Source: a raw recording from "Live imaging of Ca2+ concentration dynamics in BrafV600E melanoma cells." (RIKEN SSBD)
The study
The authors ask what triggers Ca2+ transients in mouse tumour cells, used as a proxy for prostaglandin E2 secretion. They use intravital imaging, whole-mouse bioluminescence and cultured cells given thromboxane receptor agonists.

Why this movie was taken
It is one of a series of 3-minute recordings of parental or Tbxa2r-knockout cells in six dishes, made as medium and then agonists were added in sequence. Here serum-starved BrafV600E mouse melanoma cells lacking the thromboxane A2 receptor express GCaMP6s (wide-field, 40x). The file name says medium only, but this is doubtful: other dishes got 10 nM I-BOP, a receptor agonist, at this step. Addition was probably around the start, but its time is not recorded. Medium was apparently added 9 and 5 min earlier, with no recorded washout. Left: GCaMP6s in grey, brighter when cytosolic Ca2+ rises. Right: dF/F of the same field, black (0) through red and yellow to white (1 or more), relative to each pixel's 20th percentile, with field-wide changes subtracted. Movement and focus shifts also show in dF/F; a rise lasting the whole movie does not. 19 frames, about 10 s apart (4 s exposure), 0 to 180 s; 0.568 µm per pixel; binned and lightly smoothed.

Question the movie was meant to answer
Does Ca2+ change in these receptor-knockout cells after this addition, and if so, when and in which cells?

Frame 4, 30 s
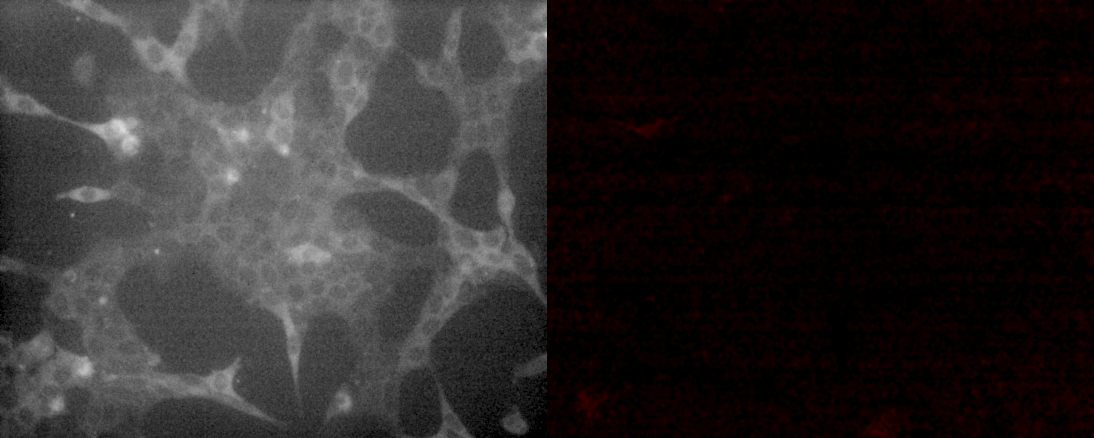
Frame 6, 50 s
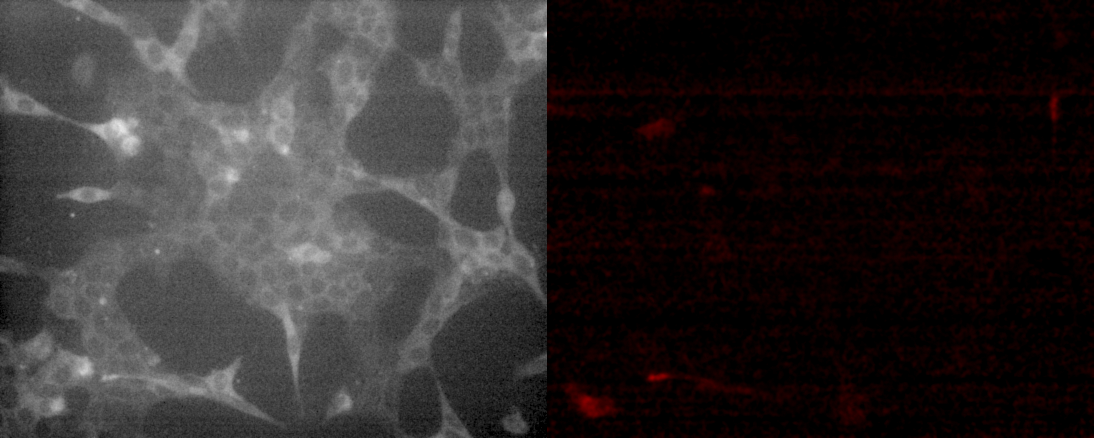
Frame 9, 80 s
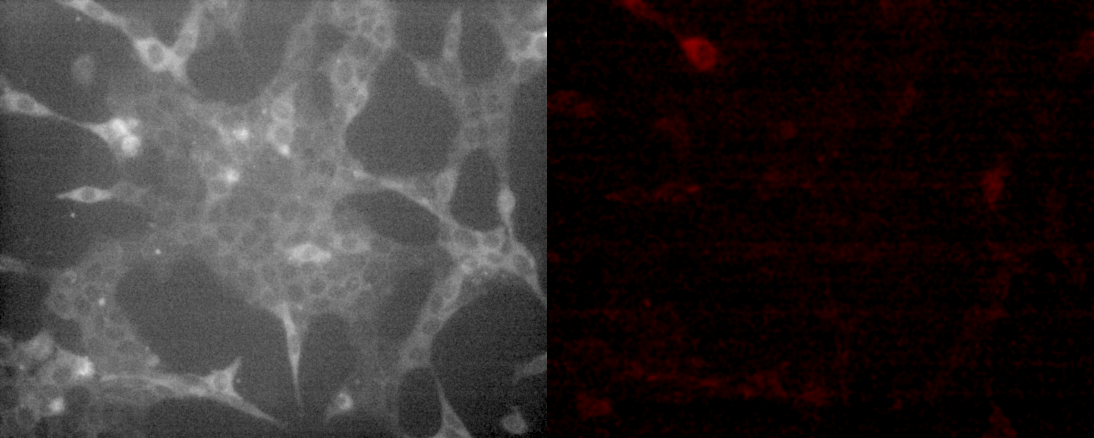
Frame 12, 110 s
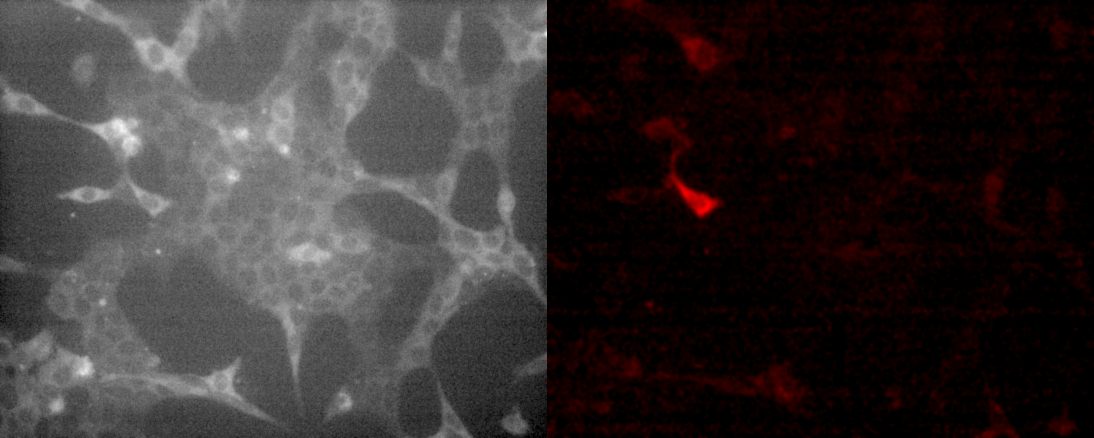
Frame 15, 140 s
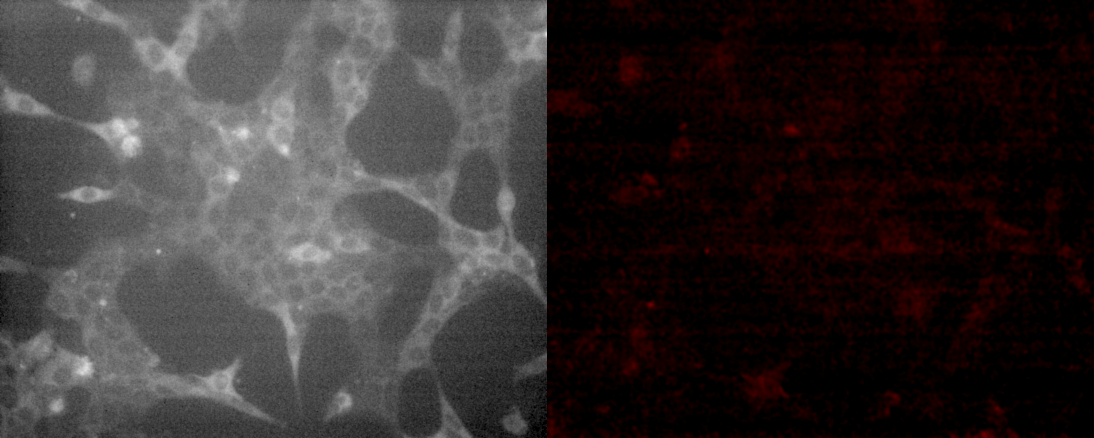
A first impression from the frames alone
Both Ca2+ events of the strongest cell occur while a travelling object passes along that cell, so contact may be the trigger. Seen: a compact spot approaches from 10 s. At about 60 s it lies at the end of the lit curve, close to the upper edge of what later proves to be the cell body, and only the curve lights. It reaches the neck where process meets body at about 100 s, and the whole cell fires by 110 s. It then leaves on the far side while the cell recovers by 140 s. Established: touch or membrane deformation can raise Ca2+ through mechanosensitive channels or released ATP. Inference: the object (debris, a cell fragment or a vesicle) may press on or release something onto the cell, with a weak first contact and a strong second one. This would make the largest event in the movie neither spontaneous nor receptor-driven. One cell and 10 s sampling leave coincidence quite possible.

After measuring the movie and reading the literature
Drifting speck crosses a firing cell, probably coincidence
A bright speck drifts across the neck of one melanoma cell just before that cell's calcium pulse, but this is the only one of 8 strong pulses in two movies with a tracked speck nearby, and when another speck later crossed the same cell its body stayed silent, so chance is the simpler reading and touch is untested.

The reader proposed that a small moving object touched a melanoma cell and set off both of its Ca2+ events. The decisive tests, a z-stack, touch with beads, a channel blocker or apyrase, cannot be run on these data, and the proposed six-dish test failed because objects could not be tracked reliably in other fields. Cause is therefore untested; only timing and position are seen.

The object is real. It drifts left at about 0.39 um/s, is within 1 um of the cell outline at 80-90 s, on the neck at 100 s and 6.5 um beyond at 120 s. The cell body rises 57% at 110-120 s and is back by 140 s.

Contact precedes 1 of the 2 events. At 60 s the process and neck light, but the object is 16 um from the process, across a visible gap, beside the body that stays dark. The second event fits better: at 100 s roughly 9% excess remains in the neck after an object template is subtracted, so a local rise under the object probably comes one frame before whole-cell firing. Overlap, smoothing and a 4 s exposure make that excess uncertain; the 110 s event itself is plain in grey.

A later movie shows the same field (r=0.987). A different, fainter object crosses the same process and neck at 30-50 s, and the body never exceeds 2.9%. The process does flash there at 10 s, with the object still 7.6 um away. Body firing thus followed 1 of 2 crossings. I-BOP had been added by then and object height is unknown, so this shows that passage is not sufficient, not that contact never matters.

Of 8 regions peaking at 20% or more in these two movies, 1 had a tracked object within 4 um at onset. One weaker case goes the other way: a spindle cell rises 7% as a large blurred object reaches its tip, though it was equally high earlier without it. Shift tests give p=0.16, 0.26 and, pooled with the later movie, 0.10.

I commit to debris passing a cell whose transient starts, for unknown reasons, in its process or neck (about 70%). Contact (12%), input from the adjoining cluster (12%) and released factors (5%) remain open. The source paper was not found. Touch-evoked Ca2+ is established with controlled indentation, and a related study excludes flowing debris as a false signal. Drifting debris should be masked before scoring.

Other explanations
1. Contact opens mechanosensitive channels, about 12%. For: timing and site at 100 s; the spindle-cell coincidence. Against: no contact at 60 s; 0 of 1 body responses to the later crossing, though that object was fainter, perhaps higher, and I-BOP had been added; ring around object A stays within -1.6 to +3.9% along its path (a ring, not segmented cells).
2. Release of something (ATP, lipid) acting at a distance, about 5%. For: both process flashes came with an object 7.6-16 um away. Against: at 60-90 s the body, 0.6-3.4 um from the object, stays within 2%.
3. Activity arriving from the adjoining cluster through the process, about 12%. For: cluster up at 40-60 s (+4.5 to +6.2%) and 110 s (+8.4%); the lit strip connects. Against: in the 500 nM movie it rises at 50-80 and 160-170 s with no process or body event; it may also be moving.
4. Processing. dF/F baselines, averaging and smoothing could not create the 110 s event: it fills a cell shape in the grey channel. They could distort the 100 s neck excess, since object and neck overlap within the smoothing and the 4 s exposure.

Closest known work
Nearest opened: PMC4168753 (passages read). AFM indentation of osteoblasts; deformation gives a local Ca2+ rise at the probe, micro-injury (about 2,800 nN) a global one. Same: local against whole-cell rise after touch. Differs: controlled forces of hundreds of nN or more, another cell type; nothing shows that a drifting speck delivers such force.
PMC10945702 (passages read). Ca2+ transients and PGE2 discharge; mechanical stress named as a candidate regulator of transient frequency in MDCK cells; Methods exclude F/F0 rises 'caused by flowing debris'. Same: GCaMP6s, drifting debris. Differs: debris is a false signal there, not a trigger; other cell type.
PMC10564127 (search opening only): Piezo1-dependent spontaneous transients and microdomains in zebrafish satellite glia; no debris.
PMC4580325 (search opening only): cell density alters agonist-evoked Ca2+ patterns in HeLa/HEK293.
Left as new: only the possibility that free debris triggers a transient, resting on one event and untested.

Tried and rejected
The automatic spot linker missed the object in question, so its empty results were not used as negatives. No arrest at the neck: speed falls gradually (0.55, 0.35, 0.29 um/s in early, middle and late segments), with one pause at 60-70 s beside the dark body. The 13% 'rise' at (224,383) near 130 s is the blurred object itself arriving, not counted as a transient. My first gap check used a distant reference (121 against about 193-212 under the object) and failed; a local profile shows the object over the gap from about 120 s. Smaller regions in the census (10-19%) were not used for the count because movement can produce them. The 10 nM movie is a different field (r=0.37).

